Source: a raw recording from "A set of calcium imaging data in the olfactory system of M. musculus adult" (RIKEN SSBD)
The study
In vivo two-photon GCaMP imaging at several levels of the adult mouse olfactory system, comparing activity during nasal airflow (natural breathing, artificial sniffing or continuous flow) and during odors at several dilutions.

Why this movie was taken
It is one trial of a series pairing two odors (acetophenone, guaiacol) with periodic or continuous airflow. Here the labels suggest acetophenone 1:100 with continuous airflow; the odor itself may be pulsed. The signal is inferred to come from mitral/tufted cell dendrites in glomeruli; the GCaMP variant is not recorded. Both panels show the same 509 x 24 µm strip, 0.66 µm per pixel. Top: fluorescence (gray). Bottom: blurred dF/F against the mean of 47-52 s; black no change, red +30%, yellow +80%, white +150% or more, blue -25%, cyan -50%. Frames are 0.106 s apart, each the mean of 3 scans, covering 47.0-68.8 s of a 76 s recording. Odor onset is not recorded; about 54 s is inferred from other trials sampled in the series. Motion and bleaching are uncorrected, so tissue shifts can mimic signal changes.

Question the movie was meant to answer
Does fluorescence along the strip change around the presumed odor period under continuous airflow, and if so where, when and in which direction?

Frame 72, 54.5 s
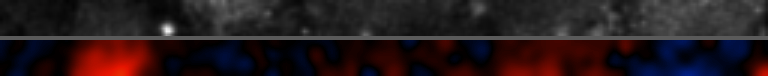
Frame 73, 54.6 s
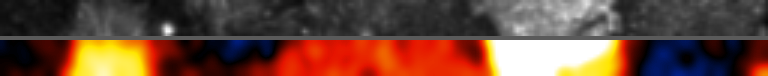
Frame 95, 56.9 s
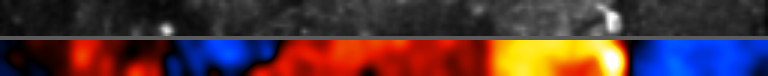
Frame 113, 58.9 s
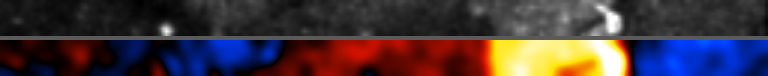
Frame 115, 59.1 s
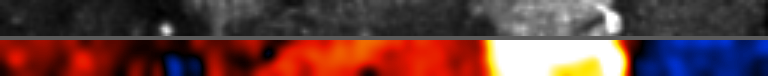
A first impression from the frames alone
Ten regular response pulses, about 0.6 s apart, under nominally continuous flow. Seen: all excited regions rise and fall on a shared beat that is absent before onset, and the pulse due near 60.8 s fails. Earlier notes report the same recording times in a repeat trial. Established: steady airflow is expected to remove the airflow rhythm. Inference: the odor is probably delivered in timed pulses, but residual breathing or a circuit rhythm engaged by odor is not excluded. If flow and odor were both steady, the rhythm would be generated in the nose or bulb.

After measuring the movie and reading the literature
Ten odor-locked pulses, probably timed odor puffs
During odor, clusters of nerve-cell branches in the mouse smell center pulse about every 0.60 seconds although the airflow is labeled continuous; the strongest cluster makes ten on-beat pulses in 6 of 6 trials, so the odor was probably delivered in ten timed puffs, although no valve record exists to prove it.

What cannot be tested comes first: no valve, odor or pressure record exists, so the cause of the beat is inferred.

When acetophenone reaches this strip of olfactory bulb, several glomeruli brighten and then pulse on one beat. The strongest tuft makes ten peaks from 54.76 to 60.22 s, about 0.60 s apart, and the next pulse does not come. The first reader's description holds, with three corrections. Middle and first-responding tufts resolve nine peaks, not ten. The tufts do not peak together: the middle lags by about 0.13 s. And 'absent' is strictly true only for the strongest tuft: in the main movie the beat frequency ranks first, weakly, in 1 of 6 regions before odor and 3 of 6 after. Movement, repeated frames and saturation do not explain the beat, and averaging three scans samples it adequately.

Where does it come from? In 6 of 6 movies, with two odors and two flow labels, the strongest tuft shows the same period (0.601-0.604 s) and ten on-beat pulses. In periodic flow the beat is there before odor, in 12 of 12 region-trials; in continuous flow in 2 of 24, near chance. So the label 'continuous' fits the air before odor, and the odor window carries the machine's clock. The first rise moves between trials by about 0.2 s and the beat moves with it in 6 of 6. Breathing would not do that. An oscillator reset by odor could, but would have to match the machine and stop after ten cycles every time.

The best explanation is ten puffs of odor, at about 0.9. The mottled tuft supports it, pulsing at 22-23% of baseline for acetophenone and 4-8% for guaiacol under continuous flow. Whether each puff also carries a pressure pulse stays open: weakly responding tufts beat less under continuous than periodic flow for acetophenone, as pure odor puffs predict, but not for guaiacol. All movies appear to be one field in one animal.

That mitral and tufted cells follow odor pulses is established; the nearest paper opened is PMC9145232, with PMC8127944 for glomerular calcium. Steady clean air imposes no slow rhythm in rats (PMC3027679). The probable source paper was not available and is known here only through citations; the file name suggests its Figure 8 or S8 plots these trials. The first reader's preferred inference is supported; as a finding it is most likely the stimulus design, so interest is low.

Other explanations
1. Flow itself becomes periodic, or each puff carries a pressure pulse, in the odor window: 0.07 as main cause; as a contributor it is open. For: same clock; the suppressed right tuft also beats. Evidence is split: for acetophenone mottled and right beat less in 2 of 2 continuous trials (22-23% and 6%) than in the 1 periodic trial (43% and 18%), but for guaiacol this fails: right is 2% periodic against 4% and 7% continuous, mottled 7% against 4% and 8%. One periodic trial per odor.
2. The animal's own breathing: 0.01. Against: phase fixed to odor onset in 6 of 6; beat ranked first before odor in only 2 of 24 continuous region-trials. No respiration trace.
3. Oscillator in nose or bulb engaged by steady odor: 0.01. For: can lock to onset. Against: must match the periodic trials within 1% for two odors and stop after ten cycles in 6 of 6.
4. Motion, duplicated frames, saturation, averaging or display: under 0.01. Against: bead checks and no duplicates; noise in trials 9 and 10 is uncorrelated (0.002), so they are separate recordings. Up to 1.65% of middle/strongest pixels saturate in guaiacol trials, which can trim amplitude. A 3-scan mean at 0.106 s samples 1.67 Hz well below the 4.7 Hz limit and damps faster signals; an alias is not formally excluded.

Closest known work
Nearest: PMC9145232 (passages opened): mouse mitral/tufted cells couple to 2 and 20 Hz odor pulse trains; 35/70 cell-odor pairs show 2 Hz coupling above blank. Same: output cells following odor pulses. Differs: electrophysiology, no artificial nasal flow in passages read.
PMC8127944 (passages opened): mitral/tufted glomerular calcium follows odor concentration, strongest glomeruli best. Differs: awake, plumes, wide-field.
PMC3027679 (passages opened): in rats, continuous deodorized flow gives no slow LFP rhythm. Same: no beat under steady clean air. Differs: rat, LFP.
PMC12506969 (passages opened): summarises the likely source paper; own data on airflow discrimination.
PMC6597857 (passages opened): calcium timing with single artificial inhalations.
PMC13330860 (passages opened): human theta organisation of odor responses; no evidence here for an internal rhythm.
Left as new: nothing in principle; only these particular trials.

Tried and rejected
Motion: bead movement at the beat is sub-pixel and no smaller after odor. Repeated frames, saturation and cross-trial duplication: not the cause. Internal oscillator and breathing: tested by period, count, ending and onset locking over six movies. Test that only partly succeeded: less beat in weak or suppressed tufts under continuous flow holds for acetophenone but not guaiacol, so it no longer counts against a pressure pulse. The middle tuft's lag (75-79 degrees in 3 of 3 acetophenone trials, 9-14 in 3 of 3 guaiacol trials) was not pursued as new: response strength differs too, and odor-dependent phase is the likely paper's subject.

